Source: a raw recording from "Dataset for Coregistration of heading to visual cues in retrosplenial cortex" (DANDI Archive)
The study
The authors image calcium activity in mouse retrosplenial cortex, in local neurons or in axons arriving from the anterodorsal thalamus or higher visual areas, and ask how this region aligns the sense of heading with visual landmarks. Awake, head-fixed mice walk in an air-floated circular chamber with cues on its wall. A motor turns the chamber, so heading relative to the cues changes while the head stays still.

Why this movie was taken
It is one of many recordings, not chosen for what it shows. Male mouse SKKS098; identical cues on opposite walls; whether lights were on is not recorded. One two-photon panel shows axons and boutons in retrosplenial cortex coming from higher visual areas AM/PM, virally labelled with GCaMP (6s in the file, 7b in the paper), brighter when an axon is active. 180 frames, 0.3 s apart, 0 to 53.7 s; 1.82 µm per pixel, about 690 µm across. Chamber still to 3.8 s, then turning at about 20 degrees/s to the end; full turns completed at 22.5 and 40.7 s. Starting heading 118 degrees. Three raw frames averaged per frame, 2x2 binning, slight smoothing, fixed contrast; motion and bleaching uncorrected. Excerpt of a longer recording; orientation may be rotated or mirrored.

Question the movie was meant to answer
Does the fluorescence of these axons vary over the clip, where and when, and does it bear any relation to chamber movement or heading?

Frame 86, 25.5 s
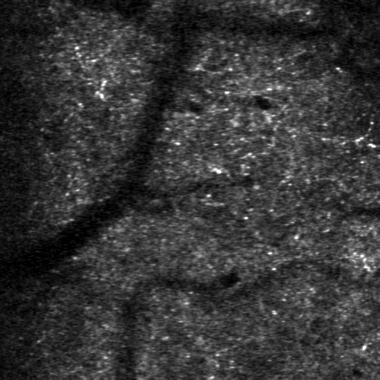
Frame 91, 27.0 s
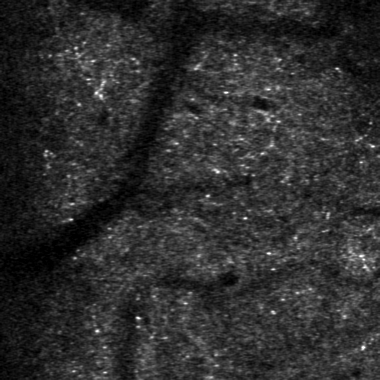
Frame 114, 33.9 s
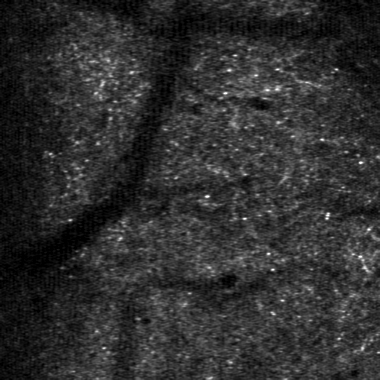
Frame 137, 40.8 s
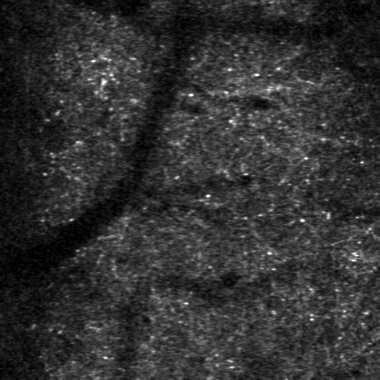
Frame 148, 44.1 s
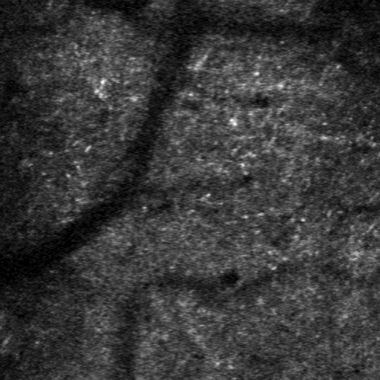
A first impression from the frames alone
A branching AM/PM axon reappears about every half turn, possibly four times in a row. The axon's shaft is clear at 25.5 to 26.1 s, at 35.1 to 36.6 s and from about 52.5 s. Pieces of a shaft lie in the same place at 44.1 to 44.7 s, which the notes did not assign to this axon. The spells fall near 65 and 250 to 280 degrees of turn two, and near 70 to 80 and 235 to 260 degrees of turn three. Their spacing is roughly 9 s, and half a turn takes about 9.1 s. An axon driven by a view of identical opposite cues would behave this way. The spell at 35 s follows no large brain displacement, while those at 25 s and 44 s do, so depth does not explain every appearance equally well. Against this, the axon was at most weak at the matching angles of turn one, and the 44 s pieces are faint and seen during displacement.

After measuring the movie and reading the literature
Visual axon lights up every half turn
In one recording, a nerve fibre from visual cortex brightened each time the rotating chamber brought one of its two identical opposite views back round, which is what the original paper reports for this pathway.

What could not be tested comes first: there is no dark, single-cue or running record for these axons, so the cause is inferred. What is seen is one axon shaft in one movie over six passes of its preferred heading.

The mouse stays in place while a chamber with identical cues on opposite walls turns around it, so an axon that reports the view should fire twice per turn. This one does. Its brightness, measured against the tissue on either side, rises sharply at 16.2, 25.5, 34.8 and 43.5 s, always within about 6 degrees of the same heading modulo 180. A fifth rise begins about 50 degrees early, at 50.1 s, and peaks at that heading; the first pass, at 7-8 s, is marginal. The faint pieces at 44 s lie on the same path. Two cycles per turn explain 52% of the variance, more than any of 1,500 randomly placed paths or 5,000 noise traces with the same memory.

Focus is a poor explanation. Seven motion and focus measures explain 11%, heading adds 49% beyond them, and displacement itself is not two-fold. Against this, several rises adjoin displacements, and in the 67 frames far from displacements heading's unique share falls to 29%.

Steady turning confounds heading with time, and this shaft was not found in the second movie of the field. Of 22 other spots tuned in both movies, 18 keep their heading and 2 fit a fixed time; deliberately misaligned movies show no such agreement. So the field is heading-locked, and by inference this shaft too.

The repeat across movies is limited. Two-fold tuning is clear in both movies of this mouse, but in the other mouse it is weak in one of three movies, missing in one and unreadable in one; the cell-body control is loose. Field mean and flanks are partly two-fold, so shared arousal or stepping at symmetric headings may contribute, although spots prefer different headings. Averaging, binning and fixed contrast could not create such a line; the short excerpt only limits the count.

The finding is not new. The source paper, PMC10082791, used symmetric cues for this purpose and reports that AM/PM axons have two-peaked tuning in light and no response in darkness; the Fig. 4E caption describes the plot. Twofold tuning of retrosplenial cells in symmetric rooms is known in rats, PMC9761682. What is left is that responses are smaller at the first pass than at the fourth, in a handful of spots that may share axons. The observation stands, the reading is supported, and both belong to the paper.

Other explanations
(1) Depth or focus change as main cause: about 2%. Against: heading adds 49% beyond seven motion and focus measures; displacement and its speed have two-fold R2 of 0.00; the 34.8 s spell has no displacement; of 9 displacement events, those at 9.0, 11.1 and 22.2 s lead to no rise. For: the events at 16.2, 24.0, 44.1 and 49.8 s adjoin rises, and sharpness is slightly two-fold (0.07). 
(2) A roughly 9 s internal rhythm not tied to heading: about 3%. Against: 18 of 22 spots keep their heading across two movies. For: this shaft is not among them, and steady turning cannot separate the two within one movie. 
(3) Running or arousal, or non-visual signals, at two symmetric headings: about 10%. For: field mean is two-fold (0.28), and the early 50.1 s rise follows a displacement. Against: displacement is not two-fold; spots differ in preferred heading. No running trace. 
(4) Light leak from the cue: about 1%. For: flank and field mean are partly two-fold (0.22, 0.28), correcting my earlier statement that the flank is flat. Against: a leak cannot give a thin line after flank subtraction, nor several preferred headings.

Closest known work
Nearest: PMC10082791 (opened): same data set, pathway and result. Left over: only the pass-by-pass sizes of one axon, which is not a new finding. PMC9761682 (opened): twofold and fourfold symmetric direction tuning of retrosplenial neurons in freely moving rats in symmetric compartments; same idea, but cell firing rather than incoming visual axons, and often kept in the dark. PMC6055052 (not opened, abstract): model based on bidirectional retrosplenial cells. PMC7064342 (not opened, abstract): visual landmarks anchor retrosplenial codes in mice. Searches 19, 20 and 23 gave no other study of AM/PM axons with symmetric cues.

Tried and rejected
The first registration call failed on a library argument and was rewritten. Same shaft in rec_16005593: traces at nine small offsets showed nothing periodic; fine structure differs there, so neither support nor refutation. Pause in rec_16005601 as a heading-against-clock test: rejected, all harmonics to 2.5 were inflated. rec_16005603 shows no two-fold tuning; darkness is possible but unrecorded, and few frames were usable. One-cycle tuning is also present in pixels of this movie (581 with R2>0.3 against 1,249 two-fold), so not every structure is two-fold. PROCESSING: averaging three frames, binning and fixed contrast cannot make a periodic line at one place; they smear onsets by about 0.3 s and the gamma distorts amplitudes. The excerpt limits the count to about 2.7 turns, and single-plane imaging leaves depth only partly controlled.

